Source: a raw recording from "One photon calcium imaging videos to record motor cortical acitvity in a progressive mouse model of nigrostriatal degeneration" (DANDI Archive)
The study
The authors use MitoPark mice, which progressively lose nigrostriatal dopamine neurons, and control mice. They image excitatory neurons of the primary motor cortex (M1), opposite the dominant paw, at several ages while the freely moving mice do a reach-to-grasp task.

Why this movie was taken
It is one of many recordings collected to follow M1 activity over age in both groups; nobody chose it for what it shows. Mouse ncb1855, MitoPark, 16-week age point; cells listed as layer 5 intratelencephalic (IT) neurons. Virally delivered CaMKII-GCaMP6f brightens as calcium rises when neurons fire. The view is from the side through a prism GRIN lens, with a head-mounted microscope. Left panel: fluorescence, fixed contrast, with out-of-focus glow; any blood vessels look dark. Right panel: local dF/F after subtracting a 25 px blur, zeroed at each pixel's 25th percentile, -0.2% (black) to +3.0% (white); active neurons flash as bright spots, but vessel edges can show with motion or width changes. Field-wide changes are removed there. Recorded at 20 Hz, 7 raw frames averaged per frame (about 0.35 s); a 59.45 s excerpt of a longer session. No motion or bleaching correction. Reach times and scale are not given; the picture may be rotated or mirrored.

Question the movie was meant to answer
Which M1 neurons are active during the session, when and how strongly, for comparison across ages and with controls?

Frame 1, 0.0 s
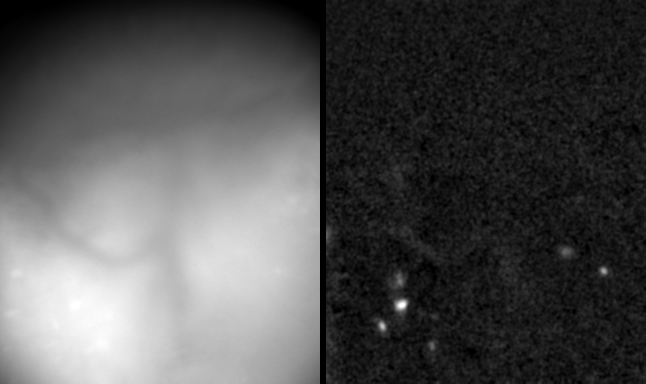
Layer 5 intratelencephalic neurons in M1 are excitatory cells that link motor cortex to other cortical areas, to the opposite hemisphere and to the striatum. When one fires, calcium enters through voltage-gated channels and GCaMP6f brightens. The indicator decays over hundreds of milliseconds, so a flash reports a spike burst or summed spikes, not single action potentials. In MitoPark mice, loss of the mitochondrial factor Tfam from dopamine neurons makes them degenerate gradually. By 16 weeks, other work would predict substantial nigrostriatal decline, which could alter M1 through basal ganglia-thalamic loops or through reduced direct dopamine input. The recording asks which neurons fire, when and how strongly; one animal cannot show a disease effect.

At the start, activity is sparse: about six cells sit above their own low-calcium level. Three lie close together in the brightly fluorescent tissue below the curved vessel, one of them much the strongest, with a weaker cell nearby and two more across the vertical vessel. These cells were already elevated, so their onsets are unknown. The softer spots are probably deeper or out-of-focus neurons. Blood in the vessels absorbs light, hence their dark outlines; the faint diagonal streak near the curved vessel is probably its edge, not firing. The dim upper tissue shows no active cells, perhaps because expression or light collection is poor there.

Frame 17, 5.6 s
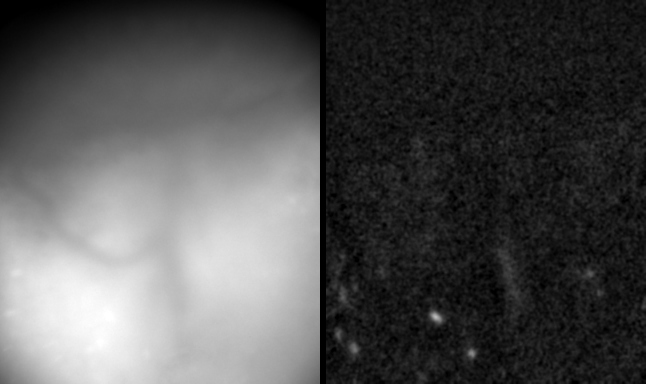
Activity passes from one small group of layer 5 neurons to another. The neuron that dominated at the start fades within about a second, as GCaMP6f would if its burst had ended. A neighbour then lights up by 1.0 s and stays elevated to about 3.1 s, longer than that decay, so it probably keeps firing. From 3.8 s the signal sits about half a cell width to one side and peaks at 4.9 s. Nearby cells do not shift, so this is a second, overlapping neuron taking over, not one cell firing throughout. Several nearby cells peak in close succession between 1.7 and 2.4 s, including a dim member of the original cluster that brightens again, then mostly fade. Such brief co-activity could reflect shared input, but without reach times it cannot be tied to movement. A neuron cut off by the lower edge beyond the vertical vessel also fires a strong, brief burst at 2.4 s.

At the edge of the bright tissue, an elongated signal appears by 1.7 s and fades after 2.8 s, perhaps a soma with its dendrite seen side-on, although lens aberration could stretch it.

Both vessels brighten faintly along their length around 1.0–1.7 s, and the vertical one again at 5.6 s. This supports the earlier non-neuronal reading: vessel narrowing or slight tissue motion would let more background fluorescence through.

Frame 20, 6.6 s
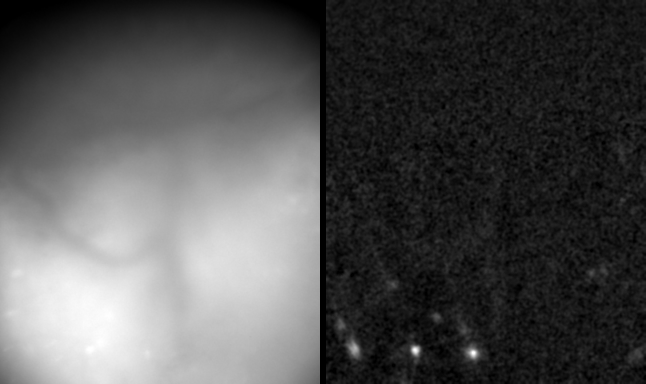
Firing shifts again among neighbouring layer 5 neurons. The cell that was brightest at 5.6 s fades steadily to a faint spot by 6.6 s, about what GCaMP6f's decay would give if strong firing stopped near the start of this interval. As it declines, a cell nearby rises from barely detectable at 5.9 s to very bright by 6.3 s and holds there, so it has probably fired a strong burst and may still be firing. A second neuron, already weakly active, climbs more gradually, suggesting spikes added over several hundred milliseconds. This overlap does not show that one cell drives or inhibits another.

Late in the interval, a tilted extension appears above the gradual riser, and a cell near the field's edge brightens along a similar tilt. These may be dendrites, though dim neighbours or lens aberration could look alike.

The vertical vessel's signal strengthens at 5.9 s and is nearly gone by 6.6 s. Such quick reversal favours tissue movement over slow vessel dilation or constriction.

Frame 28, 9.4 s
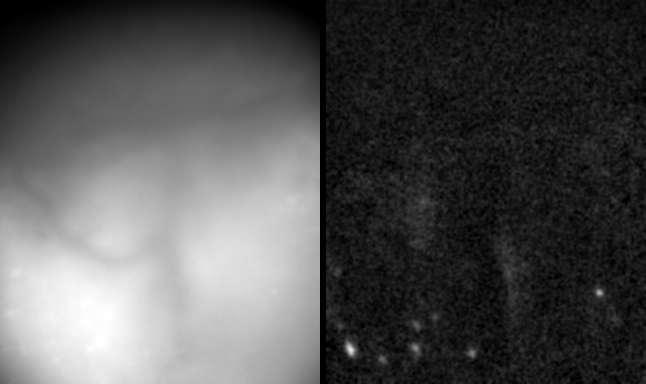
Firing spreads across more layer 5 neurons, each on its own schedule. One cell below the curved vessel flares at 7.0 s and is nearly gone by 7.7 s, as a brief burst followed by GCaMP6f decay would look. The fast riser from the last interval dims, recovers to a strong peak near 8.4 s, then weakens, so it probably fired again. The gradual riser fades slowly to 9.4 s, longer than indicator decay alone, suggesting that firing tapers. A further cell peaks near 8.4 s, and by 9.1 s one beyond the vertical vessel is bright.

The tilted signal near the field's edge is better read as several crowded neurons than as one cell with a dendrite. Its upper spot peaks at 7.7 s while the lower is dim. By 8.0 s the lower signal has jumped about half a cell width sideways and become much brighter, peaking at 8.8 s. Cells elsewhere keep their positions, so a third neuron has taken over from the dim one.

The curved vessel's faint outline gives way to a stronger vertical-vessel streak and a diffuse patch in the tissue above the curved vessel at 9.4 s. Tissue movement or blood-volume change could cause both; out-of-focus activity could contribute to the patch.

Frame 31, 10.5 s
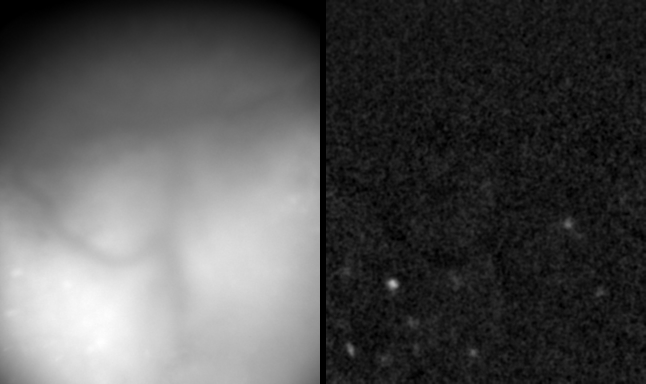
Activity thins in the lower group of layer 5 neurons while one cell just below the curved vessel fires a strong, brief burst. This is the same neuron that flared at 7.0 s, now firing again and more strongly. It is undetectable at 9.4 s, clearly up at 9.8 s, peaks at 10.1 s, when it also stands out in the raw fluorescence, and is dimming by 10.5 s. Such a fast rise and early decline fit a short spike train that ended near the peak. The elongated cell in the lower corner and several neighbours fade over about a second, as GCaMP6f would if their firing stopped or slowed. Beyond the vertical vessel, one neuron fades as another emerges faintly at 10.1 s and strengthens by 10.5 s.

The vessel streak and the diffuse patch persist at 9.8 s and vanish together by 10.1 s. This shared, abrupt loss favours tissue movement over out-of-focus firing in the patch. A small focus shift could therefore exaggerate the dimming of some cells then, but the new burst began before it.

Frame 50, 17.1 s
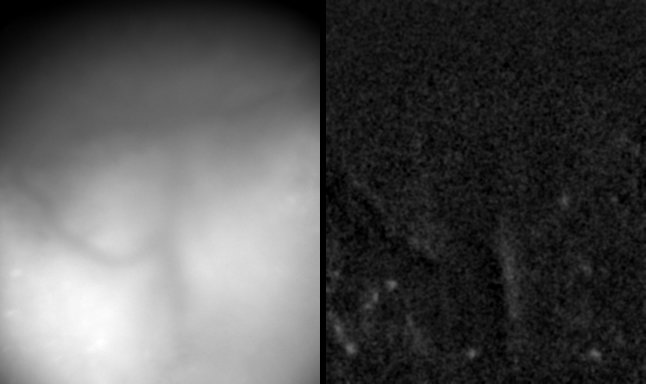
Layer 5 neurons pass through a stronger bout of firing, then quieten. The neuron just below the curved vessel fades almost to baseline by 12.6 s, flares again at the same spot at 13.3 s and peaks at 13.6 s, so it has fired a third separate burst after those at 7.0 and 10.1 s. The elongated corner cell and one near the foot of the vertical vessel rise together around 11.9–12.2 s and are bright at both 12.6 and 14.0 s. GCaMP6f decay alone would not hold them up that long, so they probably kept firing or fired repeatedly. They then dim gradually. Beyond the vertical vessel, two adjacent cells are active at 12.6 s, and another peaks near 16.1 s before fading. This partial overlap could reflect shared input, but most cells keep their own timing.

At 12.6–14.0 s a bright band runs beside a dark one along the vertical vessel; by 17.1 s the formerly dark side is bright. This reversal favours sideways tissue movement over a change in vessel diameter, so the faint spots at 17.1 s are weak evidence of firing.

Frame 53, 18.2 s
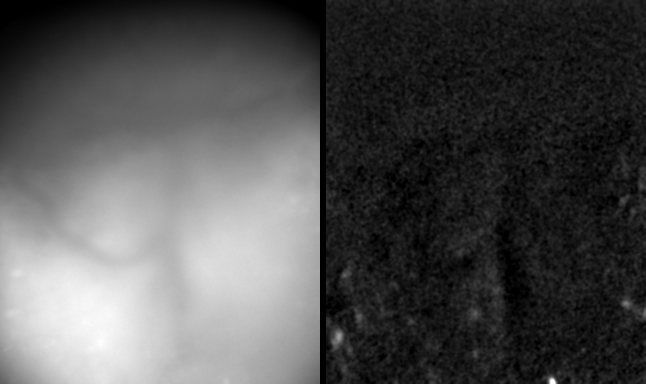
A layer 5 neuron cut off by the lower edge of the field, beyond the vertical vessel, fires the strongest burst of this interval as weaker activity elsewhere dies away. It is barely detectable at 17.5 s, bright by 17.8 s and still intense at 18.2 s, when it also shows faintly in the raw fluorescence. GCaMP6f would rise this way as calcium from a spike train accumulates. The burst grew while the vessel artefact was weak, so movement is an unlikely cause.

Below the curved vessel, another neuron peaks at 17.5 s, dims by 17.8 s and is nearly gone by 18.2 s, fitting a brief burst. A weaker cell beside the vertical vessel emerges at 17.8 s and persists.

By 18.2 s the vertical vessel's bright side has turned dark again, supporting sideways tissue movement. The new spots along both side edges, several near steadily bright cells, are therefore uncertain as firing; one at the far edge was already faintly visible at 17.8 s and is more credible.

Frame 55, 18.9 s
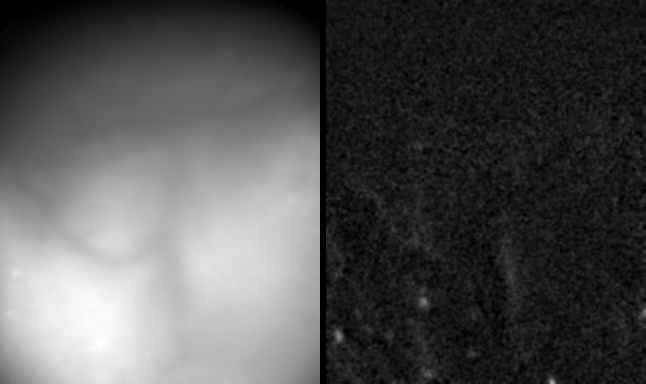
Layer 5 activity hands over again: the neuron cut off by the lower edge stays bright to 18.5 s and dims by 18.9 s, as GCaMP6f would if its burst had ended or slowed. Meanwhile, a neuron in the bright tissue below the curved vessel goes from undetectable at 18.5 s to a compact spot at 18.9 s, with a weaker one emerging beneath it near the field's lower edge. Calcium entry during short spike trains could produce such fast onsets. The cell beside the vertical vessel fades almost completely.

By 18.9 s the vertical vessel's dark side has turned faintly bright, so the tissue has probably shifted again. Most of the uncertain spots along the side edges fade as this happens, supporting a movement contribution. However, the strongest cell in the lower corner stays bright at 18.5 s and visible at 18.9 s, making real firing more likely there. The new spot below the curved vessel is round, without a dark partner, which also favours firing, though its onset coincides with the shift.

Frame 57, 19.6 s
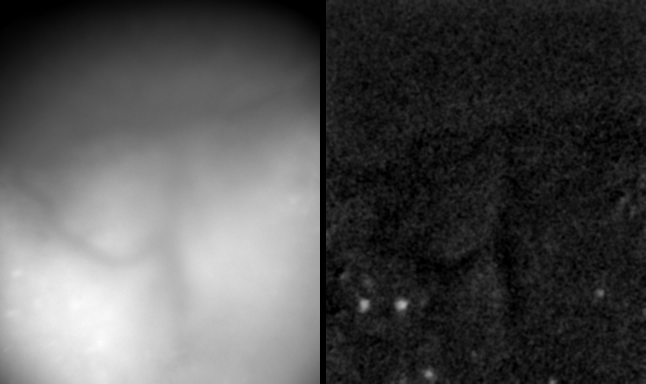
Firing passes to two close neighbours within the same row of layer 5 neurons below the curved vessel. The cell that flashed at 18.9 s weakens by 19.2 s and is barely visible by 19.6 s, fitting a brief spike burst followed by GCaMP6f decay. As it fades, two neurons beside it switch on by 19.2 s. The farther starts brighter and rises a little more, while the nearer climbs faster to become the strongest by 19.6 s, showing faintly in the raw fluorescence too, so its calcium probably rose with continued spiking. This nearer cell sits exactly where the dominant neuron was at the start of the movie, so that neuron is firing again after a long silence. All three are visible at once at 19.2 s, so this is not one cell displaced by movement. Their overlap may reflect shared input, but shows no causal chain.

The weaker neuron near the lower edge brightens, as does one beyond the vertical vessel; the corner cell and the edge-cut neuron fade.

By 19.6 s both vessels look dark, from tissue movement or possibly dilation. Faint streaks return at the far edge alongside this, again making them doubtful as firing.

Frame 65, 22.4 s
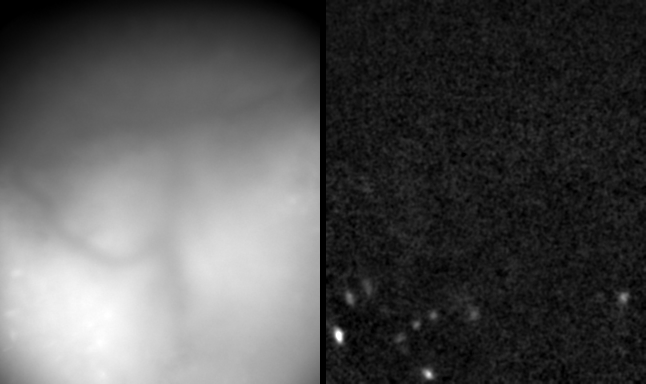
Firing moves from the row below the curved vessel to layer 5 neurons near the field's side edge. The row's two bright cells fade almost completely by 20.6 s, as GCaMP6f would after their bursts ended. A neuron near the edge, faint at 19.9 s, peaks around 21.0 s and then declines gradually. Another below it is weak at 21.3 s and very bright at 22.0–22.4 s, so it probably fired a strong spike train. Both are elongated with a similar tilt, which favours lens aberration near the edge over dendrites.

The neuron at the lower edge climbs steadily to about 22.0 s, so it probably kept adding spikes for more than two seconds. Beyond the vertical vessel, one cell peaks near 20.6 s and fades; the signal bright there at 22.4 s lies about half a cell width away, so it is probably an immediate neighbour rather than a second burst.

By 22.4 s several weaker cells are active toward the vertical vessel. The vessel outlines have almost vanished, so tissue movement is a less likely source of these spots than of earlier ones.

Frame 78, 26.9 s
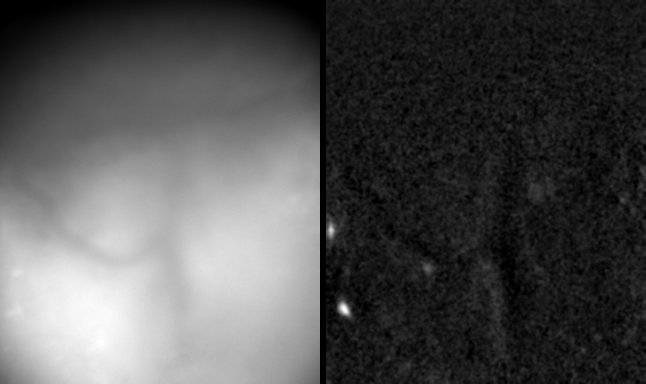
Firing thins from many weakly active layer 5 neurons to a few strong ones. The bright neuron near the field's side edge falls steadily through 23.8 s, as GCaMP6f would once firing slowed. The signal that outlasts it is a separate cell just above, which overlaps its fading glow, flares at 24.5 s and lingers to 25.5 s. Meanwhile, a neighbour peaks at 23.8 s and is fading by 24.5 s, fitting a brief burst, as a small lower group becomes active. The lower-edge neuron and those toward the vertical vessel also decline.

A further cell above these is weak at 25.5 s, very bright at 26.2 s and still strong at 26.9 s. Both edge neighbours are visible together at 25.5 s, so this is another cell's spike train, not displacement. A neuron just below the curved vessel peaks more modestly near 26.2–26.6 s, then dims.

At 26.9 s paired bright and dark bands return along the vertical vessel, suggesting renewed sideways tissue movement. The compact spot at the side edge was already rising at 26.6 s, before the bands, so it is probably firing, although movement may add to its brightness.

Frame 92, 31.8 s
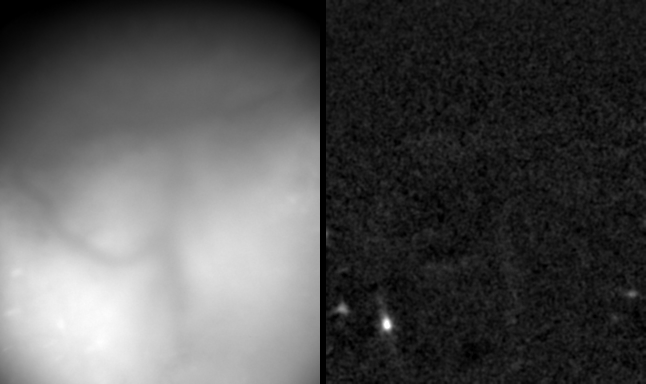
One layer 5 neuron near the field's side edge stays active for most of this interval, while others fire briefly around it. It dims to a low at 28.0 s, is strong again at 28.7 s beside a weaker neighbour, and brightens twice more, at 29.4 and 30.4 s, before fading to 31.8 s. GCaMP6f decay cannot produce repeated rises, so it probably fired a series of bursts about a second apart. The bands along the vertical vessel are strong at 28.7 s but weak at 30.4 s, when the cell is nearly as bright, so tissue movement does not explain the series.

Below the curved vessel, a different neuron from the one visible at 26.9 s peaks at 27.6 s and is nearly gone by 28.7 s. Another, deeper in the bright tissue, peaks near 29.4 s and fades by 31.1 s, fitting short bursts.

By 31.8 s, a previously undetectable neuron flares strongly enough to show in raw fluorescence, with little vessel artefact. A faint tilted process extends above it, possibly its apical dendrite seen side-on, although lens aberration could contribute.

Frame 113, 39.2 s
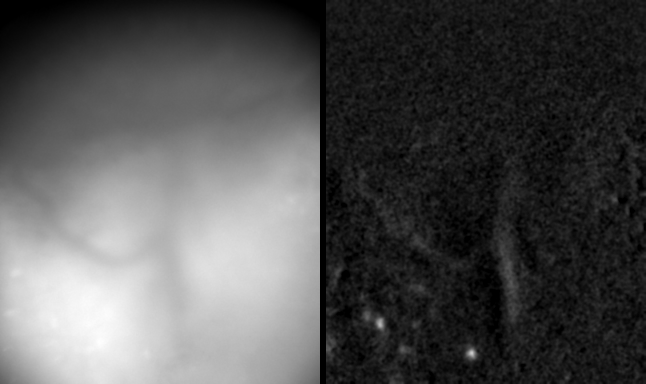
Layer 5 firing falls to a near-silent lull, then restarts in a few neurons. The cell that flared at 31.8 s is much weaker at the same spot by 32.9 s and gone by 34.3 s, as GCaMP6f would decay after one burst. Several neurons beyond the vertical vessel are active at 32.9 s, and a small group below the curved vessel at 34.3 s. By 35.7–36.7 s almost none remain, apart from faint signal near the side edge and one modest cell beyond the vertical vessel. Vessel artefact is weak then, so the lull probably reflects reduced firing, perhaps from less shared input; its relation to behaviour is unknown.

A neuron near the foot of the vertical vessel is faint at 37.8 s and bright by 39.2 s, also showing in raw fluorescence, so it probably fired more strongly. Another flares toward the side edge. Paired bands along the vertical vessel mean tissue has moved again at 39.2 s, leaving the weaker spots and edge streaks doubtful as firing.

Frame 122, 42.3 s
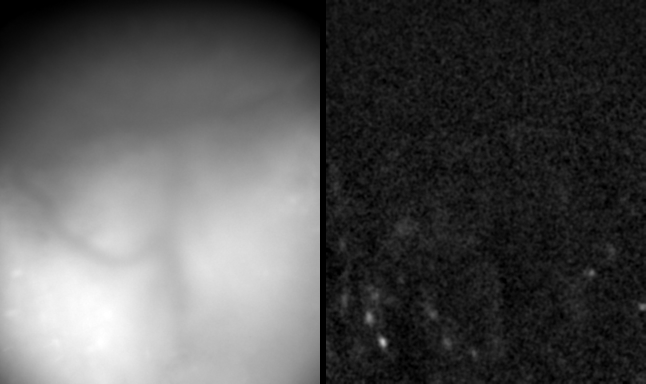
Three neighbouring layer 5 neurons toward the side edge fire in alternation, and one of them fires in two bouts. The cell that flared there at 39.2 s weakens as the one below it peaks at 39.9 s. That second neuron is faint by 40.9 s, then climbs again to a strong peak at 41.6–42.0 s, so it probably fired a second burst. The third stays weak until 40.6 s, is the brightest at 41.3 s, then declines as GCaMP6f would after firing ended or slowed. All three keep their positions and brighten at different times, so displacement alone cannot explain the sequence.

The neuron near the foot of the vertical vessel fades slowly, suggesting tapering firing, while one beyond the vessel emerges at 42.0 s and persists.

The vertical-vessel streak weakens at 40.6 s, returns at 41.3 s and is almost gone by 42.3 s. The second neuron is dimmest at 40.9 s, when the streak has already begun to return, so its dip is probably a real pause in firing. A faint diffuse patch above the curved vessel outlasts the streak, leaving some out-of-focus activity there possible.

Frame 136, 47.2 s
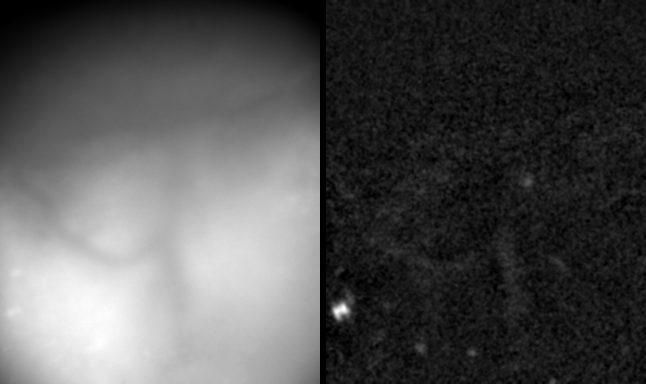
Layer 5 activity contracts from a scattered group to two dominant neurons lying side by side at the field's side edge. The one farther from the edge is part of an elongated, multi-cell signal at 43.0 s and is weak at 44.1 s, then climbs through 44.8 s to a peak at 45.5 s. As it dips, its neighbour nearer the edge, about one cell width away, rises from near baseline to its own peak at 46.2 s; the first then fires again at 46.5–46.9 s. What looks like one intense plateau is therefore overlapping bursts from two cells, bright enough to reach the top of the display scale. Vessel artefact is nearly absent at 45.5–46.5 s, so movement did not create them.

The two neighbours bright at 42.3 s dim: one is nearly gone by 44.1 s, while the other fires again at 43.8 s and weakly at 45.1 s. A neuron near the foot of the vertical vessel flares at 44.1 s and dims slowly, suggesting tapering firing. Beyond that vessel one cell fires briefly around 45.5 s, and the neuron cut off by the lower edge bursts at 46.2 s.

A small cell near the vertical vessel's upper end is visible at 46.9 s, before both vessel outlines return at 47.2 s, so it is probably firing.

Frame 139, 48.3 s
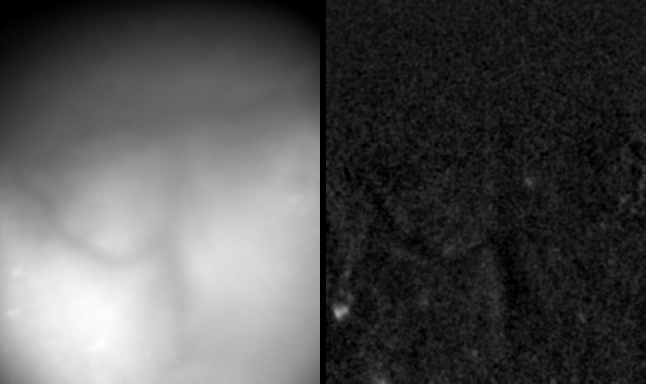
The two dominant layer 5 neurons at the side edge wind down at different rates. From 47.2 to 48.3 s the one farther from the edge falls to less than a third of its signal, as GCaMP6f would decay once firing stopped. Its neighbour nearer the edge loses only about a third, so it probably kept adding some spikes. The decline is already clear at 47.9 s, when vessel artefact is almost absent, so movement is an unlikely cause. A cell just above the pair brightens modestly at 47.6 s and then fades, probably a small separate burst.

The cell near the vertical vessel's upper end remains at 47.9 s without the vessel streak, which supports real firing. Two weak cells below the curved vessel emerge then; one is gone by 48.3 s and the other is barely visible, fitting very few spikes. A signal at the lower edge also appears at 47.9 s and persists.

By 48.3 s the vertical vessel's formerly bright band is dark with a bright band beside it, so tissue has shifted sideways and the far-edge streaks are doubtful as firing.

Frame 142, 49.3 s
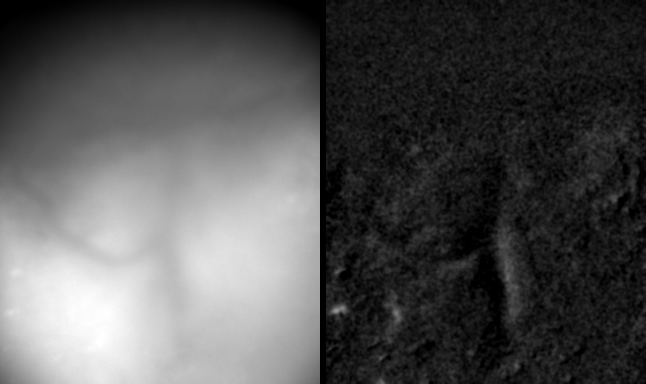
One of the paired layer 5 neurons at the side edge fires again. The cell farther from the edge brightens at 48.6 s and dims by 49.0 s, while its neighbour nearer the edge keeps fading slowly, so the brief rise comes from the first cell alone, probably from a few added spikes. Vessel artefact is weak at 48.6 s, which makes movement an unlikely cause.

Beyond the vertical vessel, the cell near its upper end stays modestly active to 49.0 s, supporting real firing. A second cell below it appears at 48.6 s and is faint by 49.0 s, fitting a very brief burst. Below the curved vessel, a compact spot emerges at 49.0 s, probably another neuron starting to fire.

By 49.3 s the vertical vessel's bright and dark sides have swapped relative to 48.3 s, so the tissue has moved the other way. The elongated signal near that new spot and the simultaneous loss of weaker cells are therefore unreliable measures of firing. The side-edge signal's flattened outline mostly reflects the two adjacent cells, although movement may sharpen it.

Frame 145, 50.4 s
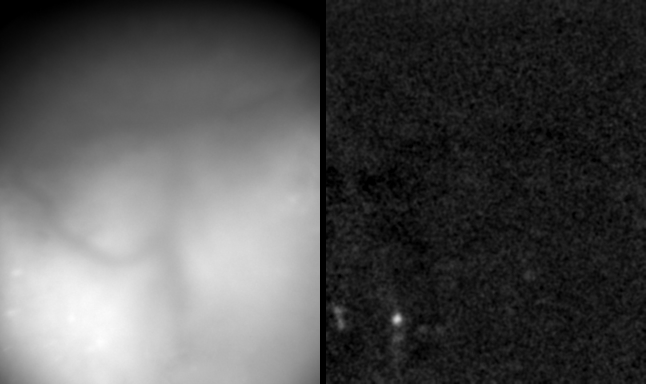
One layer 5 neuron below the curved vessel builds to a strong burst while the rest of the field stays quiet. It remains modest at 49.7 s, then climbs through 50.0 s to a compact, intense spot at 50.4 s that also shows in raw fluorescence. GCaMP6f would rise this way as continued spiking adds calcium. Over the same period the vessel streaks fade and then vanish, so movement is an unlikely cause. The elongated signal I called unreliable at 49.3 s was therefore probably at least partly this cell. Faint extensions above and below it at 50.4 s may be its dendrites or dim, out-of-focus neighbours.

Two weak neurons beside it are visible together at 50.0 s and nearly gone by 50.4 s, fitting very few spikes.

The side-edge signal stays flattened to 50.0 s because its two adjacent neurons are both fading there. By 50.4 s it becomes a tilted pair of dim spots as one of them fades further and a cell below them begins to brighten.

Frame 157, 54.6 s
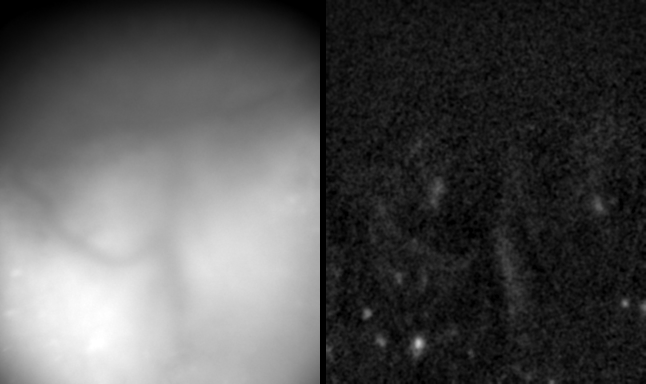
The strongest layer 5 neuron below the curved vessel ends its burst, and firing passes to a succession of others. Its signal peaks at 51.1 s, falls by 51.8 s and is a faint trace by 52.5 s, as GCaMP6f would decay after spiking stopped or slowed. Dark and bright bands flank the vertical vessel at 51.1 s, so tissue movement may exaggerate that peak, but the rise began before they appeared. The lower of the two side-edge spots brightens at the same moment and fades more slowly.

With little vessel artefact at 52.5 s, a neuron closer to the curved vessel brightens, then declines over the next second or so. Another near the lower edge flashes then and is gone by 53.2 s, when the neuron cut off by the lower edge beyond the vertical vessel flares in turn. Each probably fired a brief burst.

Two lower cells emerge at 53.9 s; one grows strong by 54.6 s. The soft, elongated signal above the curved vessel is already visible at 54.2 s, before the vessel streak returns at 54.6 s, so it is probably an active, out-of-focus neuron. The soft spot near the far edge strengthens only with the streak and remains less certain.

